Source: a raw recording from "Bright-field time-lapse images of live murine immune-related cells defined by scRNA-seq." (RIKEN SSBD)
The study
The depositors filmed single live mouse cells in bright field, then isolated each with an automated cell picker and profiled it by single-cell RNA sequencing, which gave its type. One set covers three cell lines (T cell, leukemia, hematopoietic progenitor); the other covers primary peripheral blood mononuclear cells (CD4+ T, CD8+ T and B cells).

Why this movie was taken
It is one recording of many in a collection pairing label-free movies with sequencing-defined cell types; it was not chosen for a particular event. It shows one primary CD4+ T cell. There is no fluorescent marker: grey levels are optical contrast and depend on focus. Nikon Ti2-E inverted microscope, 20x objective, one focal plane; 30 frames, 1 min apart, 0 to 29 min. The field is a 32 x 32 µm crop, enlarged 4x (bicubic) to 0.08 µm per pixel from 0.32 µm, so fine detail is limited. Contrast is fixed; no frames were dropped or averaged. The crop appears to be re-centred on the cell in each frame (inferred), so travel cannot be read. No treatment, stimulus or control is recorded; strain, medium, temperature and substrate are not given.

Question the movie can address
What do the cell's outline, size, internal texture and optical contrast look like over 29 min, and do they change?

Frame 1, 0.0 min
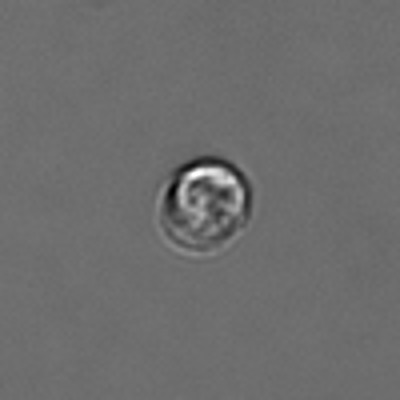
A primary mouse CD4+ T cell sits alone in the field. A circulating T cell of this kind is mostly nucleus, with a thin shell of cytoplasm holding a few mitochondria, the centrosome and small vesicles. Beneath the membrane, cortical actin and myosin, tied to the membrane by ERM proteins, keep it round. In other work, chemokine or antigen-receptor signals inactivate ERM proteins and loosen this cortex, and the cell polarises into a leading edge and a uropod, or spreads [PMC7073024]. No stimulus is recorded here, so the movie asks how steady an apparently unprompted cell's shape and texture are before its RNA is read.

The cell is compact and about 7 to 8 µm across with its fringes, as expected for a small, unactivated lymphocyte, and no long protrusion or uropod is visible. It looks lopsided: a strongly refracting round body sits off-centre, and a fainter crescent extends beyond it on one side, meeting it at small notches. The crescent could be a thin cytoplasmic margin or a broad, shallow bleb. However, the body's edge is dark outside and bright inside, while the crescent's edge is bright outside, which suggests two contours at different heights relative to focus. A B cell filmed on the same plate starts with a similar pairing on the same side, so focus and oblique illumination probably create much of this asymmetry. The mottled interior probably mixes condensed chromatin with overlying organelles, which bright field cannot separate. The smooth edge suggests an intact membrane, but viability is not directly tested.

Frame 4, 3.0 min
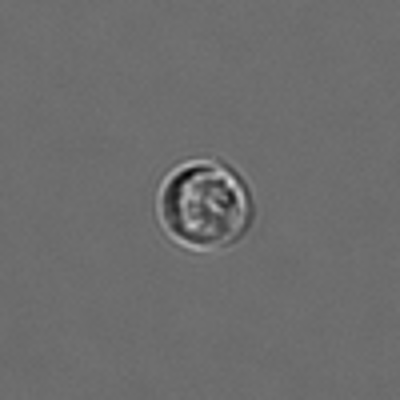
The T cell appears to shift between a rounded and a two-lobed form from one minute to the next, but these shifts may not be its own movement. It is nearly round at 1 min, then at 2 min measures roughly 9 by 7 µm with its fringes, with a strongly refracting cap beside a rounded body and notches between them. By 3 min it is compact again, with a thin crescent on the cap side. A second curved contour nevertheless runs inside the cell at 1 and 3 min too, so the cap seems to overlap the body by varying amounts and not simply to appear and vanish.

Cortical remodelling could do this: actomyosin contraction pushes cytoplasm into a weaker patch of cortex, then the cortex rebuilds and draws the bulge back. Blebs grow within tens of seconds in other cells [PMC9337749], so one could come and go between frames. A lopsided, loosely attached cell that rocks would also vary the overlap. Against both as the whole explanation, a B cell on the same plate shows a similar cap and inner contour on the same side during its first minutes, which independent blebbing would not predict. Focus passing through the cell under oblique light is therefore at least a large contributor.

The mottled interior also differs each minute. The cell shows no sustained spreading or lasting uropod.

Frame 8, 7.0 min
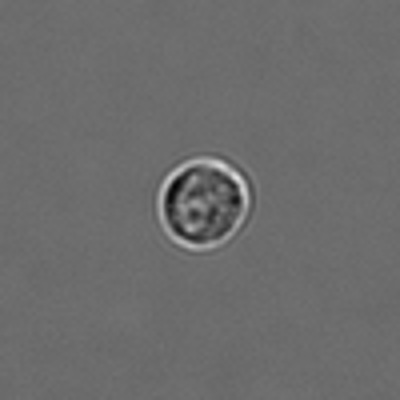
The T cell settles into its most symmetrical form so far, as its double contour merges into a single rim. At 4 min one side carries a strongly refracting cap. By 5 min this is a faint crescent with a notch, and by 6 to 7 min it has nearly merged into an even, continuous rim. The body inside that rim stays near 6 µm across, or 7 to 8 µm with its fringes, so there is no sign of gross swelling or shrinkage.

A pale arc curves through the interior at 4 and 5 min, continuing the inner contour present since the start, and fades by 6 to 7 min. It could be the border of a lobe overlapping the body, or the nuclear margin, and its loss would then fit a retracted lobe. But a B cell filmed on the same plate shows an arc and an outer crescent with nearly the same orientation at 4 to 5 min of its own recording, and likewise gains a clearer rim at 6 min. Two unrelated cells would hardly retract lobes in step, so a shared change of focus under oblique light is the simpler cause.

The cap's staying on roughly one side is therefore no evidence for a weak patch of cortex, and the rounding may be partly a clearer view of a cell that was already nearly round.

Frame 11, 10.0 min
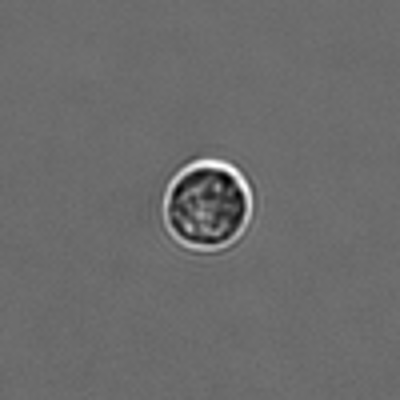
The T cell holds a nearly spherical shape, about 6 µm across inside its bright rim and 7 to 7.5 µm with it, as expected when cortical tension is even and no polarity is established. The exception is a shallow notch in the rim at 8 min, on the side where the caps appeared, gone by 9 min. It may be a small cortical fold or the edge of a weak bulge, seen in only one frame.

The interior is less steady than the outline. Its pale and dark patches change between 7 and 9 min so that few can be followed, while part of the pattern carries over from 9 to 10 min. Rolling of a round, loosely held cell would redraw the interior without altering its outline; organelle or nuclear movement and focus drift could contribute.

The rim is brighter on the former cap side even without a lobe. The same side is brightest in a B cell on the same plate, so this asymmetry is probably set by the light path and not by the cell.

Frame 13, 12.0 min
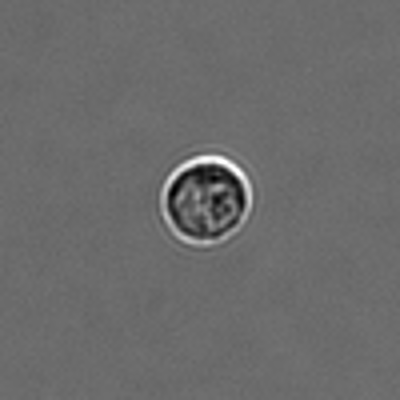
The T cell stays in its rounded state: it keeps a smooth, unbroken edge and a width of 7 to 7.5 µm, with no lobe, notch or protrusion at 11 or 12 min. Even cortical tension with no polarity would hold it this way, and the steady size gives no hint of osmotic swelling or shrinkage. A slight flattening on one side at 12 min is too small to count as a shape change, and a bleb that came and went between frames would be missed.

The interior still turns over completely, from fine speckling at 11 min to coarser pale areas parted by dark patches at 12 min. In resting lymphocytes, condensed chromatin is not known to rearrange wholesale within a minute, so the nucleus or whole cell is probably turning, with focus drift adding to the effect. Small organelles moving over the nucleus could contribute, but they would be less likely to redraw the entire pattern.

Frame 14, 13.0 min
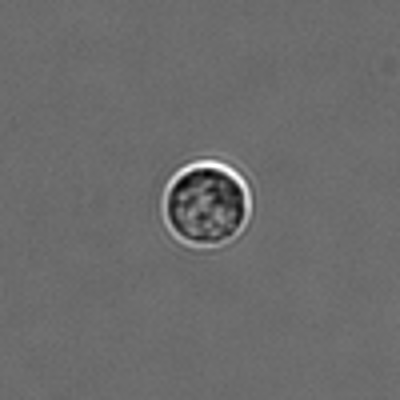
The T cell remains rounded and unpolarised. The slight flattening at 12 min is gone by 13 min, leaving a nearly circular, unbroken edge about 7 µm across, with no lobe or protrusion. A cortex under even tension would hold this form, and the small change in outline is no more than frame-to-frame variation.

The interior has changed again: the broad pale areas split by a dark band at 12 min have given way to finer, more evenly scattered mottling. The brighter arc of the rim stays on the same side while this happens. If the cell is rolling, a feature fixed to its surface should have moved with the interior, so the arc is probably set by the illumination, as suspected earlier. A nucleus turning inside a stationary cell, or a shift in focus through chromatin and overlying organelles, would also leave the rim in place, so rolling is still not established.

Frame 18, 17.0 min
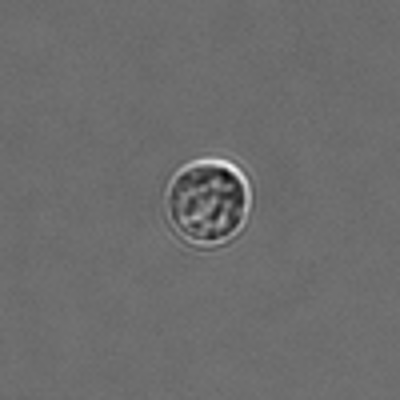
The T cell looks briefly uneven and then round again, on the same time scale as a fall in optical contrast, so only part of this is likely to be a change in the cell. At 14 min its outline has a break on one flank and a flatter side, and a pale arc inside the edge sets off a narrow crescent. At 15 min the edge on that side is hard to trace and seems to taper to an irregular end. By 17 min the edge is again nearly circular, about 6 µm across inside a rim that remains weaker than at 10 to 13 min.

A shallow lobe or fold, or a lopsided cell turning over, would explain the arc and the flattening at 14 min. But the crescent lies opposite the bright rim, where the rim fades over the same frames, and a B cell on the same plate also loses rim contrast on that side from 14 min. Focus probably moved closer to the cell's middle, which would make the faded edge look irregular or narrowed. The apparent narrowing at 15 min is therefore not secure, and the fading is not evidence of membrane loss. No lobe outlasts the interval.

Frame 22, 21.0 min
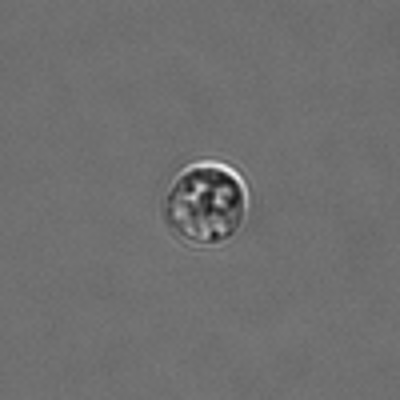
The T cell stays rounded and unpolarised through this interval, about 6 µm across inside its rim, with no distinct lobe or uropod and only slight unevenness of the edge at 19 to 20 min. Its cortex is apparently holding an even shape while the interior keeps presenting new patterns, ending in coarse pale patches separated by dark ones at 21 min.

A pale arc just inside the edge, opposite the bright rim, is present at 19 and 20 min and gone at 21 min. It may be the border of an off-centre nucleus, with a thicker cytoplasmic crescent beyond it. However, it appears while the rim on that side has almost vanished and overall contrast is at its lowest, and a B cell on the same plate, also low in contrast, shows pale arcs on the same side at 15 and 19 min. A focal plane close to the cell's middle under oblique light would produce such arcs in both cells, so the arc is weak evidence for nuclear position. The poor contrast also limits how much of the interior's turnover can be credited to movement.

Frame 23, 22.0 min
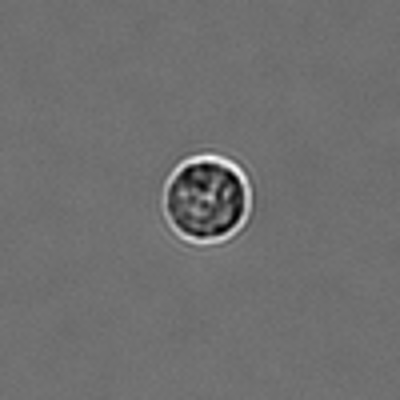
The T cell keeps its rounded, unpolarised form. Its dark body is about 6 µm across inside the rim, the same as at 10 to 13 min, and its edge is nearly circular with no lobe, notch or protrusion, so the cortex is apparently still under even tension and nothing suggests swelling or spreading.

What changes is how the cell refracts light: the rim, bright on only one side at 21 min, is now a thick ring all the way round, and the coarse pale patches inside have given way to a darker, finer mottle. A B cell filmed on the same plate also brightens around its rim between 21 and 22 min of its recording, so a change of the microscope's focal plane is a better explanation than this cell moving in height. The ring is therefore not evidence of a thickened membrane or cortex.

Because focus alone could redraw the interior here, this turnover adds little support for a rolling cell or turning nucleus. The ring remains brightest on its usual side, again consistent with uneven illumination.

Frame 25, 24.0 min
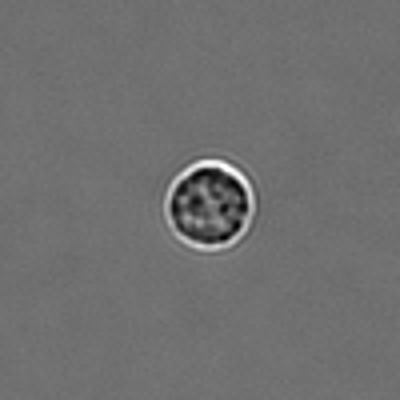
The T cell stays rounded and unpolarised, its dark body still about 6 µm across, but its contents are turning inside that steady outline. The thick rim stays nearly the same from 22 to 24 min, so a large focus change is less likely to explain this turnover than the one before it. The mottled pattern is not simply replaced: turned in one direction within the image plane, it matches itself best after about 35° to 40° between 22 and 23 min and about 10° to 15° between 23 and 24 min, and comparing 22 with 24 min directly gives about 60°. A dark patch near the middle moves less than 1 µm per minute, as such turning would produce. The whole cell may be pivoting on a weak attachment, or the nucleus may be turning within it; a round outline cannot separate these.

At 23 min a pale line sets off a smoother, darker crescent opposite the brightest rim, without any bulge in the outline. This favours the edge of an off-centre nucleus beside cytoplasm over a lobe, though it is lost by 24 min among coarse pale patches. Slight corners in the edge at 24 min are too small to call a new protrusion.

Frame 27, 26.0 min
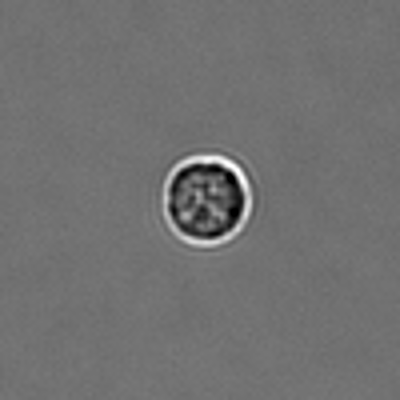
The T cell remains rounded and unpolarised while its interior keeps changing. The corners noted at 24 min do not grow: the edge is slightly flattened on one flank at 25 min and nearly circular again at 26 min, apart from a faint dip beside the brightest rim. With the dark body steady at about 6 µm across, these look like minor cortical fluctuations or small tilts, with no sign of spreading or blebbing.

Inside, scattered patches at 24 min give way to finer mottling at 25 min, then to branching pale streaks around a broad dark patch at 26 min. From 24 to 25 min the pattern again fits a turn of about 20° to 25° in the same sense as before, which supports slow turning within the image plane. From 25 to 26 min the match is weaker and shows no turn, and the broad dark patch cannot be securely traced to the one before it. Turning therefore seems to slow or pause while something else alters the texture: rolling out of the plane, organelle movement or small focus changes.

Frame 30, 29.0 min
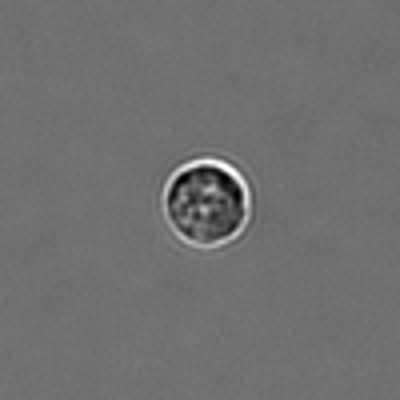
The T cell ends the recording rounded and unpolarised, its dark body still about 6 µm across. The edge becomes slightly scalloped and flattened beside the brightest rim at 27 min, then evens out by 29 min. This is probably a brief cortical fluctuation or tilt, since no lobe follows.

Inside, much of the pattern persists. The branching streaks and the dark patch of 26 min are still in place at 27 min. The later frames then fit best with a further turn in the same direction as before, by about 30° to 28 min and 10° to 29 min, while finer patches change on top of it. Such continuity argues against rapid rolling of the cell and suits slow, intermittent turning of the cell or its nucleus, with small organelles shifting over it. The ring thins and the dark border fades opposite the bright rim at 29 min, so tilt or focus also contributes.

Over 29 min, an early lopsided, doubled outline, probably due in good part to focus, gave way to a clearly round form, without sustained spreading, a lasting uropod or division. That is compatible with a resting cell, although activation state and viability remain untested.

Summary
A small CD4+ T cell is mostly nucleus inside a thin cytoplasmic shell. Cortical actomyosin tension, coupled to the membrane by ERM proteins, is known to keep such cells round until a signal polarises them [PMC7073024]. This cell looks lopsided at 0 min, roughly 9 by 7 µm with two lobes at 2 min, and capped at 4 min, with a second contour curving through its interior until about 6 min. It is nearly spherical from 7 to 13 min, looks uneven at 14 to 15 min as contrast falls, and is round again from 17 to 29 min, with its body steady at about 6 µm inside the rim. Real bulging or rocking could contribute to the early lobes, but a B cell on the same plate shows similar caps and arcs on the same side in its first minutes, so focus and oblique light probably explain much of them. From 22 min the interior appears to turn slowly and intermittently, always in the same sense. No sustained spreading, lasting uropod or division appears.

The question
The movie answers this partly. The apparent outline changes: lopsided at 0 min, two-lobed at 2 min, and mostly round by 10, 17, 22 and 29 min. The body inside the rim shows no gross swelling or shrinkage, although 2D images cannot give volume. Internal texture changes in most frames, but not completely: much of it persists from 26 to 27 min, and several other steps fit a turn of 10° to 40° per minute. Optical contrast also changes: a dark outer edge with a bright inner arc at 0 min has become a bright outer ring by 10 min, fades from 14 to 21 min, and returns at 22 min. The B cell on the same plate broadly shares this course, which points to the focal plane, so the early lobes, the inner arcs and the uneven look at 14 to 16 min cannot be taken as biological. One cell cannot link these features to CD4+ identity or activation; other CD4+ T cells in the collection range from one with an unchanging interior to one that extends and lengthens.

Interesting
1. The early lobes and arcs recur in a B cell on the same plate, on the same side, within the same few minutes. I am fairly confident that focus and illumination contribute strongly, and unsure whether any real bulging remains. Fast 3D imaging with membrane and F-actin labels, with and without a myosin II inhibitor, would separate blebbing, rocking and focus.

2. From 22 to 29 min the interior seems to turn in one direction, in steps of up to about 40° per minute with a pause around 25 to 27 min. The cell may be pivoting on a weak attachment, or its nucleus may be turning. My confidence is moderate that turning occurs and low on which part turns. Labelled DNA and a surface mark, imaged as rapid z-stacks, would show this.

3. A crescent appears opposite the brightest rim at 14, 19 to 20 and 23 min. The first two coincide with fading contrast and are probably optical in part. The one at 23 min, seen with a strong rim, may be cytoplasm beside an off-centre nucleus, perhaps a weak resting polarity. My confidence is low. Co-labelling nucleus, membrane and centrosome would test this, and rotating the illumination would reveal an optical cause.

